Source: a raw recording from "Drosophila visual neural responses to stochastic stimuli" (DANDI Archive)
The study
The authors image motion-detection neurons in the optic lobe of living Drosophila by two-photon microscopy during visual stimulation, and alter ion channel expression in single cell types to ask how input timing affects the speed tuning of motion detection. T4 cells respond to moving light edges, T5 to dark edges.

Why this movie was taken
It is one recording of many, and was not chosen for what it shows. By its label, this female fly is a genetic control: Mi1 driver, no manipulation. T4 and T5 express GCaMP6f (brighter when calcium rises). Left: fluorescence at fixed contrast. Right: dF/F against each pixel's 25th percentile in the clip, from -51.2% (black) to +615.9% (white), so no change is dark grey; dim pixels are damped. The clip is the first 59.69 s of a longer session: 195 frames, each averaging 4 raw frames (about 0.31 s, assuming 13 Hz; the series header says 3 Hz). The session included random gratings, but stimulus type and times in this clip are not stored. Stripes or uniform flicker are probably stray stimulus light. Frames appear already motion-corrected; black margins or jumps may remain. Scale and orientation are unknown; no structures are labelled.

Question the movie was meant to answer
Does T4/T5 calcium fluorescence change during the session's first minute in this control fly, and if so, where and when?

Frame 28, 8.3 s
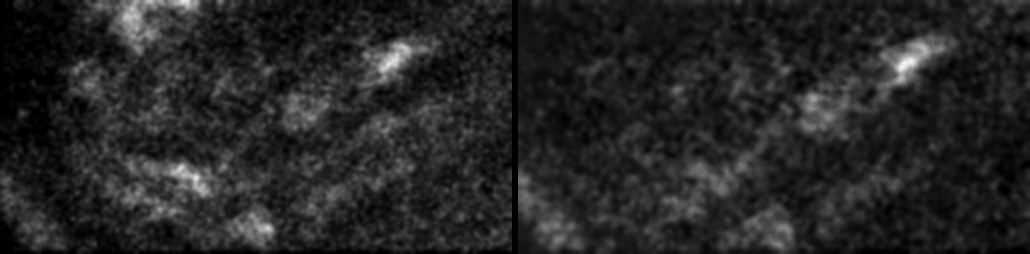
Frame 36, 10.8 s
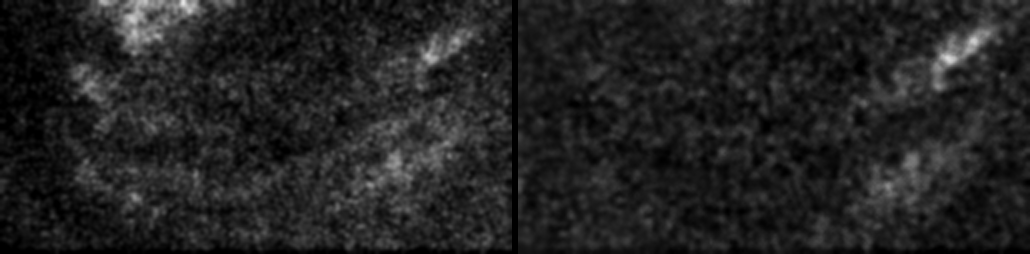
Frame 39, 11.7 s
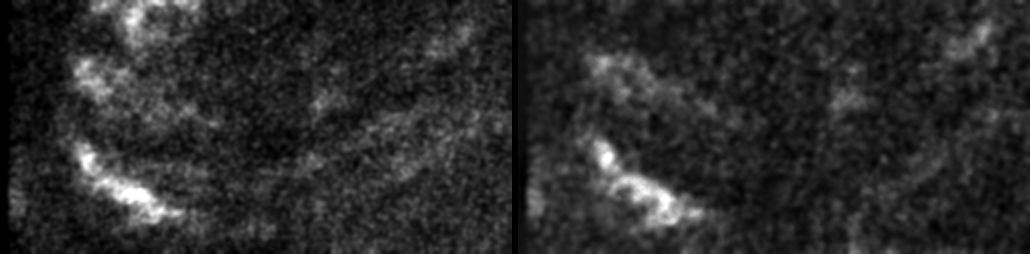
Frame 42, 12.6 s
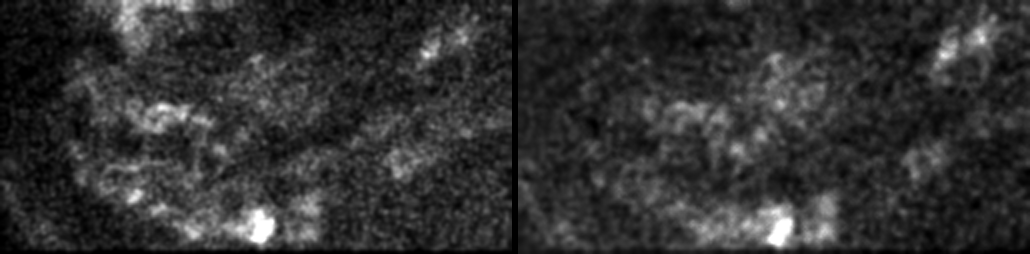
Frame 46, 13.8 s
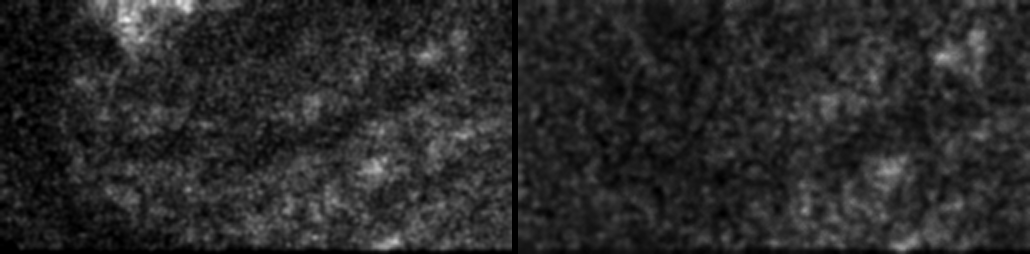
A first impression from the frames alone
The same thin process lights at the start of all three brightening bouts and was not made out in the darkening ones. Seen: an oblique streak of nearly the same position and tilt appears at about 8.3 s, at 33.5-33.8 s and at 57.5-57.8 s, each time early in the bout and beside the strongest onset patches. It is not evident at 23.7-25.5 s or 46.8-47.7 s. Inference: it could be a single T4 axon or tight bundle whose columns are reached first by each bright edge. If so, one neurite's ON-selective calcium can be followed across repeats without any T4/T5 label. The 8.3 s example is fainter and broader than the others.

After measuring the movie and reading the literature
One thin fibre flashes when the screen brightens
In one control fly, a thin fibre between two bands of motion-detecting nerve tissue lit up in the same place at the start of 3 of 3 episodes of apparent brightening and in 0 of 2 of apparent darkening, as a light-edge (T4) cell should, but neither the stimulus nor the cell was identified and no dark episode matched the bright onsets.

What cannot be tested comes first. Stimulus times, T4 and T5 labels, depth and the 13 Hz frames are not available, and no dark bout reproduced the onset pattern with which the streak appears. The finding is one process in one fly: present in 3 of 3 brightening bouts and 0 of 2 darkening bouts.

The streak is real. A blind search found the same line, within 1 px and 0.3 in slope, in all three bright bouts and other lines in the dark ones. A line fitted on bout 2 alone predicted bouts 1 and 3 (+40 and +63 raw units, z 5.6 and 10.1) while dark bouts were at or below quiet level; the largest of 109 quiet windows was +17. Limits: in an earlier search, peak heights in bright and dark windows overlapped, single frames of the second dark bout reach 36-47, and tissue beside the line also brightens.

Processing is unlikely to have made it. The line is present without my registration, and smoothing or averaging four raw frames cannot create a repeated oblique line, although averaging blurs its timing, display smoothing widens it, and the one-minute excerpt limits dark bouts to two. The stored motion correction cannot be undone. It is not blur of the bright outer spot, which was as bright or brighter with the line silent. A depth shift remains possible: landmark match was lower in bouts 2 and 3 than in the dark bouts, but it was normal when the line appeared in bout 1.

Polarity is inferred from background light, which rises in the three bouts and falls in the two. The streak goes with a patch pattern common to the three onsets (r 0.52-0.84), without a dark counterpart (at most 0.36). Later sweeps do have dark counterparts (0.65, 0.53), but the streak is not clearly part of those sweeps in light, so its absence in dark says little about direction. An ON-driven T4 neurite is the likeliest reading, about 60%. A single axon, and columns reached first by each edge, are untested. Another thin process lights in a dark bout.

Among five other movies, one repeats its onset pattern across bright bouts and four do not clearly; the process itself cannot be sought there.

The source paper could not be read. The nearest opened paper, PMC8769539, already assigns unlabelled single T4 and T5 terminals by ON and OFF responses. What is left is one ordinary example, useful as a candidate ROI for the full session.

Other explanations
1. Direction or screen position rather than polarity: the onsets share a direction or region that neither dark bout matched; then T5 is possible too. For: onset pattern absent from 2 of 2 dark bouts. Against: apparent light polarity, known T4 ON selectivity. About 25%.
2. Fibre brought into the plane by movement at onset, with steady or rising fluorescence. For: landmark match is 0.90-0.92 in frames 110-112 and 187-190, below every D1 and D2 frame (0.924-0.972), so dark bouts do not match for movement. Against: line present in frames 27-28 at match 0.967 and 0.964; low-match frames outside streak windows mostly lack it (frames 38-40, 134, 146, 178: -7 to +23), though frame 4 gives +33; no relation in quiet frames (r -0.15 with match, 0.11 with shift). One landmark cannot measure depth. About 10%.
3. Blur or crosstalk of bright patches. For: the flanks rise too. Against: line beats its brighter flank in 3 of 3; silent when the outer spot is as bright or brighter (bout 1 second phase, D1). About 3%.
4. Noise or coincidence: repeat within 1 px and 0.3 slope in 3 of 3. Under 1%.
5. Stray light: not expected as an oblique line about 30 px long. Under 1%.

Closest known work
Nearest: PMC8769539 (opened, passages): GCaMP6f in T4/T5; single T4 or T5 axon terminals identified by contrast- and direction-selective responses to ON and OFF edges. Same: polarity used to assign unlabelled processes. Differs: terminals, known edges in four or eight directions, repeated. Left as new: only this one thin inter-layer process in one fly, with less stimulus information.
PMC5582866 (opened, passages): T4 ON, T5 OFF in the lobula plate with hand-drawn ROIs; known stimuli.
PMC5047565 (opened, passages): T4/T5 axon terminals to gratings; not ON versus OFF.
PMC8371135 (opened, passages): T5 can access ON information across its receptive field, which weakens polarity as a strict T4/T5 label.

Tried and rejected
Blur of the outer spot: rejected, silent at similar or higher spot brightness. Registration artefact: rejected, line found without registration. Template circularity: rejected by leave-one-bout-out. My earlier statements that flanks stay at quiet level and that dark bouts match for axial movement were wrong and are withdrawn. Duplicate frames: none. First registration call failed on a library argument. ON-only line search in other movies favours patches, uninformative. Another thin process near x 290, y 180-220 lights in D1 at frames 79-81, so visible thin processes are not restricted to bright bouts.

